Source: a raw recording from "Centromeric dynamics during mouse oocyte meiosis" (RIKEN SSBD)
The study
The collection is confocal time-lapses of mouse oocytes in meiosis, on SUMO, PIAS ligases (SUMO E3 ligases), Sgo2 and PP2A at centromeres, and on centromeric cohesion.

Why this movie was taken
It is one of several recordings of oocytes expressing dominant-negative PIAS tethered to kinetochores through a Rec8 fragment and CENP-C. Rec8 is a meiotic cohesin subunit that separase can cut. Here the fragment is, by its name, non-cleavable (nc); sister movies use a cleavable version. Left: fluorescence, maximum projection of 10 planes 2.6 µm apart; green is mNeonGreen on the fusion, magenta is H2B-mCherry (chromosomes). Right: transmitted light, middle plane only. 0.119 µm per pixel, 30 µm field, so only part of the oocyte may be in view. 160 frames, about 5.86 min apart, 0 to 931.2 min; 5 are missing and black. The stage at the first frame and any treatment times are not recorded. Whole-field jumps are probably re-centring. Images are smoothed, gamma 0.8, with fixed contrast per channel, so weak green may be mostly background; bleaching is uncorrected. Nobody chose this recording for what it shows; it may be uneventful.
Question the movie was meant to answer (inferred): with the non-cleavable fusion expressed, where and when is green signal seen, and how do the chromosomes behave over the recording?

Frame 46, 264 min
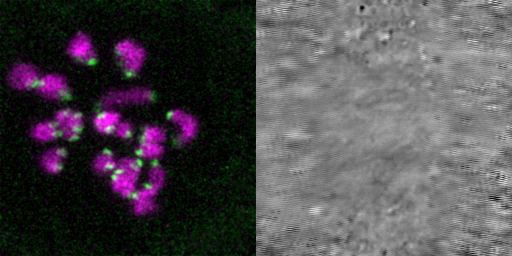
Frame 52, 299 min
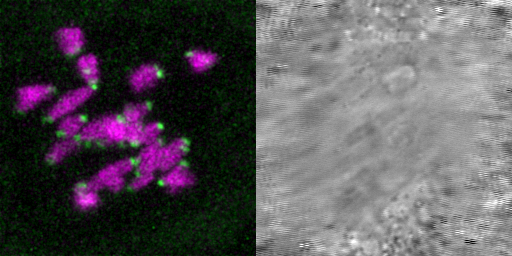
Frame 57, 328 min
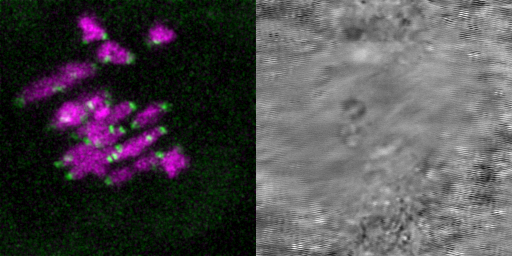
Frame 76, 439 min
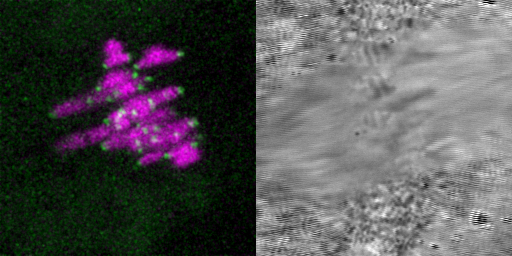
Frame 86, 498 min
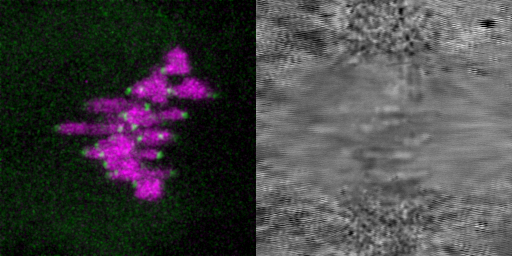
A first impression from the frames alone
Central bivalents are drawn into long thin rods while edge bivalents stay compact. The bivalents take two shapes in the same spindle for over 3 h. Edge bivalents are short, with fusion foci about 3 µm apart and arms bulging outward. Central ones become slender rods whose projecting arms alone reach roughly 7 µm (about 422 and 498 min) and look dimmer in H2B per length, as if chromatin were stretched. In meiosis I, chiasmata and arm cohesion resist the pull. The contrast could reflect chiasma position, stronger pulling near the spindle centre, or softened arm linkage or chromatin. Overlap in the projection can fake length, and sister movies with either Rec8 version show similar rods, so cleavability is an unlikely cause.

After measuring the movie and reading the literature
Long and short chromosome pairs share one spindle
In this dividing mouse egg cell the outermost chromosome pairs mostly stay short and bulky for about three hours while some inner pairs are rods about twice as long, but an automatic measurement finds only a weak link between position and length, and the cause was not tested.

In meiosis I each bivalent is pulled from both ends and held together by chiasmata and arm cohesion. The first reader saw central bivalents become long rods while edge bivalents stayed compact.

The missing test came out mostly against a clean position rule. Pairing the fusion foci automatically in 34 frames gave a median spacing of 3.3 µm near the lateral edges and 4.4 µm inside, but length rose with depth in only 19 of 34 frames, and inner pairs ranged widely. Across six oocytes the edge median was the smaller in four, three if only unambiguous pairs count, and the larger in L27 and cleavable L17. The automatic pairing misses some visible rods and can make false pairs in the crowded middle, so it weakens the rule without disproving it.

What is seen is narrower. Two bivalent shapes share this spindle from about 328 to 521 min. By hand, the outermost bivalents have foci 3.1 ± 0.4 µm apart (9 measurements) and isolated inner or flanking ones 5.9 ± 1.2 µm (12), repeats of a few objects chosen unblinded. Two rods at frame 89 stand clear of the mass at 6.8 and 6.3 µm, so overlap does not explain every rod. It may explain others, which have extra foci along them. One near-edge bivalent reaches 5.4 µm, and the edge object is not always clearly compact.

Projection could have produced part of the pattern: it merges inner bivalents, hides tilt and depth, and planes 2.6 µm apart can dim thin rods. The lower H2B per length therefore does not show stretched chromatin. End-on sections and an edge-to-middle measure were inconclusive.

The cause is untested. The nearest paper opened, PMC12457643, describes outer bivalents left unstretched in Kif11-haploinsufficient oocytes, no spatial bias in controls, and earlier work in which inner chromosomes stretch sooner. The rods here are below the 12 µm of hyperstretching in PMC4507009, so they are probably ordinary stretched bivalents and the short ones are what needs explaining. Uneven pulling is the best guess, at about 40%. Late alignment is a serious rival, because in L15, L27 and L45 several compact bivalents lie on the pole side of the plate.

Left as new is only that mixed shapes, with a weak position effect, occur with kinetochore-tethered PIAS(dn). No untethered control exists here, and the source paper could not be found. Original stacks, three-dimensional focus tracking and control oocytes would decide.

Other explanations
(a) Late or incomplete alignment: short bivalents are those not yet properly bioriented, wherever they lie. About 25%. For: in L27, L15 and L45 several compact bivalents sit to the pole side of the plate, not at its lateral edge. Against: the top one in the main movie has foci on either side along the spindle axis for hours. (b) Projection: overlapping or tandem bivalents lengthen some inner rods, and tilt or depth can shorten others. About 15% as the main cause; it does not explain frame 89. (c) Size sorting, inner bivalents being smaller: about 10%; width times length suggests half the H2B in rods (inference), but size alone should not double focus spacing, and end-on sections gave no trend. (d) Tethered PIAS(dn) hindering outer stretching: about 7%; no untethered control. (e) Softened arm linkage or chiasma position: about 3%; 6-7 µm is below the 12 µm set for hyperstretching in PMC4507009, and nothing here reads chiasmata. Non-cleavability is not needed, since cleavable L45 shows both shapes.

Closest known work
PMC12457643 (opened), the nearest: in Kif11-haploinsufficient mouse oocytes inner bivalents stretch and outer ones do not; controls show no spatial bias. Same: two stretch states by position. Differs: genotype, three-dimensional kinetochore tracking, no SUMO manipulation. Left as new: only that similar mixed shapes occur in oocytes with tethered PIAS(dn), with a weak and inconsistent position effect. It cites Takenouchi et al. 2024, which checks did not find and I did not read. PMC3816256 (opened): loss of Sgol2 increases stretching through lost MCAK; no inner-outer comparison in the passages read. PMC4507009 (opened): hyperstretching above 12 µm in aged oocytes. PMC11496499 (search entry only): Aurora-B SUMO site and spindle alignment.

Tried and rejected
Automatic pairing is kept as a result that went largely against a clean position rule. End-on cross-section against radius, main frames 96-97 and L45 frames 84 and 86: the segmentation merged (15-16 objects) or split (29-31, against an expected 20) bivalents; the rank correlation of area with radius ran from -0.09 to 0.51 in the first and -0.19 to 0.31 in the second; no conclusion. Edge-to-middle axial extent: ratios 0.45-0.82, main 0.48, L17 0.51; overlap inflates the middle, and in the main movie one cap is long (6.1 µm) and the other short (2.95 µm), since a cap can hold two neighbours. Frame 57 rod of 7.25 µm has foci along it and may be overlap. My first draft called the observation fully confirmed and the compact L15 bivalents 'outer'; several of those are pole-side.

